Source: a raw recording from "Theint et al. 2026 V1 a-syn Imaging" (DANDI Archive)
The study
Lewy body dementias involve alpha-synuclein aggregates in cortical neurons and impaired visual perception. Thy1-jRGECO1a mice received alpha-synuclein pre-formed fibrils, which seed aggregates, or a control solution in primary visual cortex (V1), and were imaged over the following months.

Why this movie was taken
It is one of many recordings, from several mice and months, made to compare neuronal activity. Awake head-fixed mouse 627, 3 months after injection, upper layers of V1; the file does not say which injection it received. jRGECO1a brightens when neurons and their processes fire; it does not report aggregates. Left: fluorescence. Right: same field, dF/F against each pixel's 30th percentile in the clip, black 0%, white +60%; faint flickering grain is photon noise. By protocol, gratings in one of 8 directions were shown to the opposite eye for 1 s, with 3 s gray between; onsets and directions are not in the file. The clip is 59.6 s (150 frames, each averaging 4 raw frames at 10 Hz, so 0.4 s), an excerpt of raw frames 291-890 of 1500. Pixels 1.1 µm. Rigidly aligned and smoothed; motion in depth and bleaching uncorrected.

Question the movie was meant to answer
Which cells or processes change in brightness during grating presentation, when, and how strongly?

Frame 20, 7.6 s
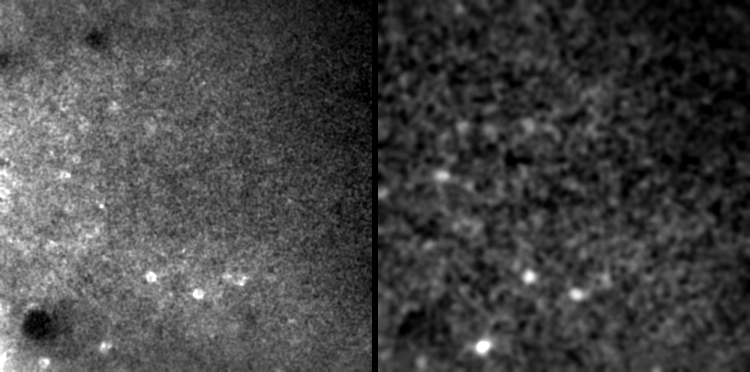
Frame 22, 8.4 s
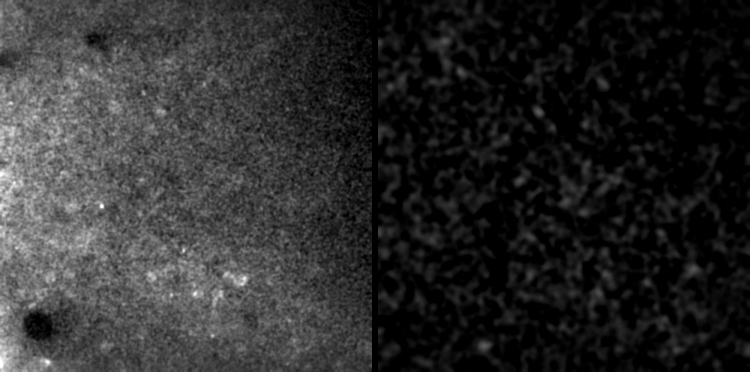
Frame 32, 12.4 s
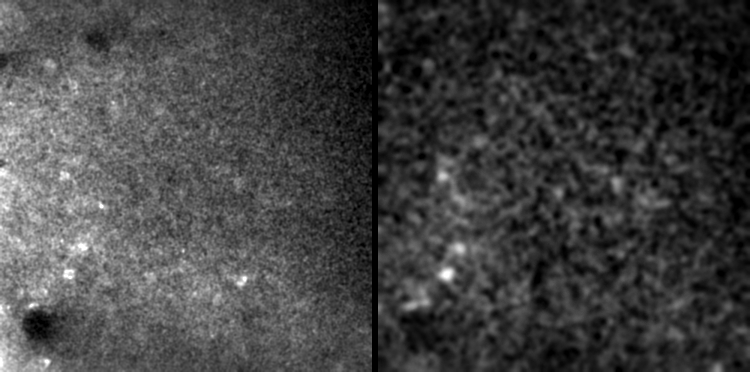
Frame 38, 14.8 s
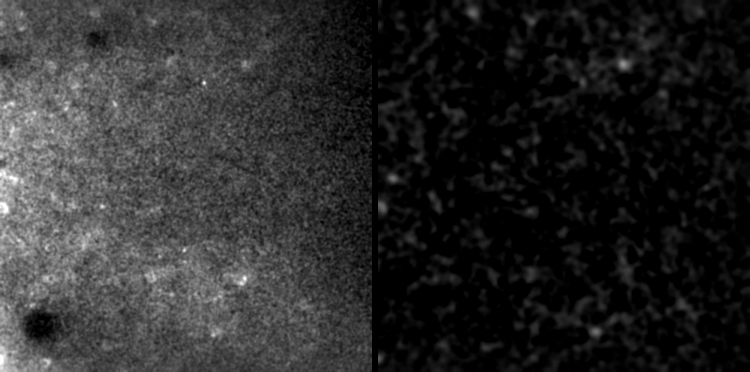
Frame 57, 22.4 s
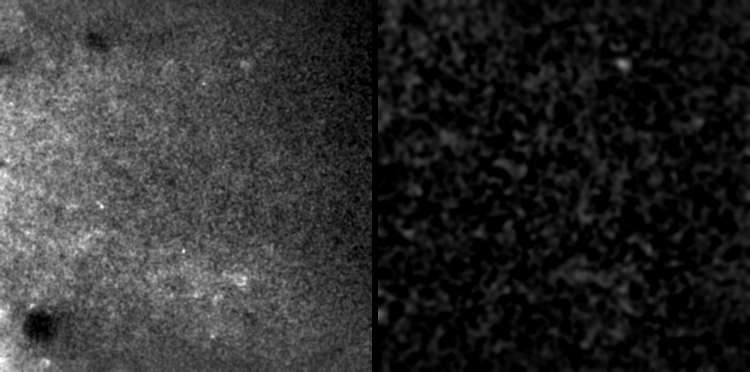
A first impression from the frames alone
A second cycle-locked neuron fires about 1.6 s after the neuropil pulse and skips cycles. Seen: the same compact site is bright at 7.6, 11.6, 23.6 and 35.6 s. These are spaced by 4, 12 and 12 s and all sit at the same phase, 1.6 s after a neuropil pulse. It is not raised at 47.6 or 59.6 s, which share that phase. It also surges at 12.8-13.2 s, off this phase. Inference: it could be a direction-selective or offset cell answering only some gratings, and it complements the distant soma, which follows the pulse itself. The notes treated its events separately and missed the shared phase.

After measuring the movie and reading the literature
One visual neuron answers some grating cycles
One nerve cell in a mouse's visual cortex lit up at the same moment of the 4-second stimulus cycle in 4 of 15 cycles and also twice at other moments, which looks like an ordinary selective or unreliable visual neuron and is one of many such cells in the movie.

What cannot be tested comes first. Grating onsets, directions and the rest of the recording are not available, so direction selectivity, an offset response, and even grating drive of this one cell are inferred rather than seen.

What is seen is clear. A ring-shaped soma brightens at 7.6, 11.6, 23.6 and 35.6 s by 20-36% dF/F and is flat at 47.6 and 59.6 s. Its largest event, 12.8-13.2 s, is off that phase, as the reader said. A sixth peak at 56.4 s, also off phase, was missed. Changing centre or radius alters nothing, and cell-free disks reach z>2.5 in 1% of frames. Averaging and alignment cannot make a lone bright soma; the excerpt does limit us to 15 cycles.

Is it tied to the cycle? Folding at 4.0 s gives p about 0.001-0.002, and six other periods give nothing. Against this, peak clustering depends on threshold (4 of 6, p=0.013; 3 of 5, p=0.09), 18 of 100 cell-free disks also pass the fold test, and the cell was chosen for looking locked. I accept the locking as likely.

It is not a singular second neuron. In this clip 28 of 57 sites pass the test, and 25 of them are active in only two to six cycles, against 5 of 100 disks. Four of the five other movies show the same excess; the fifth has only 10 sites. I first thought its phase was the common one. Tested, that fails: the population preference is not significant, only 2 of 27 other locked sites share its bin, and other cells are no more active than usual at its peaks.

The 1.6 s delay is not a latency. In a 4 s cycle it is also 2.4 s before the next pulse, and in two other movies somatic activity builds before the pulse and drops after it. The pulse is not a uniform light leak, but its neuropil origin is unproven: one steady punctum argues against a gain change and another does not.

The likely account, about 75%, is an ordinary visually driven V1 neuron that answers some gratings and fires at other times too. The nearest work opened shows tuned Thy1-jRGECO1a cells in V1, and another shows variable somata beside reliable neuropil. Nothing new remains beyond this individual cell. A fixed direction order is not supported. The injection is unknown, so nothing bears on alpha-synuclein, and the source paper could not be read.

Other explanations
1. Chance alignment of spontaneous firing, about 13%. For: 2 of 6 peaks, including the largest, are off phase; clustering is not significant at z>3; 5 of 6 peaks fall in the first 36 s; the cell was picked for looking locked. Against: the fold test and control periods.
2. Offset-response cell, about 8%. For: if the pulse follows grating onset, 1.6 s later is after a 1 s grating ends. Against: nothing shows the pulse marks onset; 1.6 s after is equally 2.4 s before the next pulse, and in other6 and other5 somatic activity builds before the pulse and falls after it.
3. Residual neuropil or field brightness, under 5% for the events themselves, which are soma-shaped and exceed the ring. It does contribute to the fold test: 12-39% of cell-free disks pass across the six movies.
4. Light leak, laser gain or focus behind the field pulse: does not affect this cell's events. A uniform leak is disfavoured (change of 7.5 units at mean 59 and 16.8 at mean 127). Pure gain is disfavoured by one steady punctum that rose 17.7 units, near its surround's 16.5; a second punctum rose 19.4 against 13.6, about in proportion to its brightness, which goes against this. So the pulse's neuropil origin is unproven and depth motion is not excluded.
5. Fixed 8-direction order: not supported. The 7.6 and 11.6 s events do not recur 32 s later (z 0.7, 0.0). A pseudorandom order remains possible.

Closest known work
Nearest: PMC6181368 (passages opened), the Thy1-jRGECO1a mice; subsets of V1 layer 2/3 cells give tuned responses to gratings in 8 directions. Same indicator, area and stimulus class; differs in anaesthesia and in having known directions and repeats. Half-decay of 110-180 ms fits events fading within one or two 0.4 s frames. Nothing is left as new beyond this individual cell.
PMC5519560 (passages opened): in mouse V1 gratings drive neuropil more reliably than neighbouring somata, whose responses are highly variable. Same contrast of a regular field signal with cells that skip; differs in indicator and known timing.
PMC7092962 (passages opened): about half of mouse V1 neurons imaged with two-photon respond to gratings; preferred-direction responses in superficial layer 2/3 average 15.5% dF/F.
PMC4537103 (passages opened): late V1 reactivation after a brief grating flash; similar delay, but no evident long-delayed LFP activity for flashes over 200 ms, so a poor match to 1 s gratings.
PMC8643497 (passages opened): striatal fibril seeding raises layer 2/3 activity in somatosensory cortex; related disease model, no such cell.

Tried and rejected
Shared phase with the population: suggested by raw counts, rejected on testing (p=0.07 and 0.20; 2 of 27 locked sites in the same bin). Co-activity of other somata: three others are strongly active at 7.6 s, but over all six peaks it is average, p=0.30. Fixed 8-cycle direction order: no recurrence at 32 s for the first two events. Matching the cell in the two later movies of mouse 627: fields look different. Peak-only statistics depend on threshold, p=0.013 to 0.28. Cell-free disks also pass the fold test, 12-39% by movie, so raw counts of locked sites overstate locked neurons; 'locked yet skipping' separates sites from disks better.

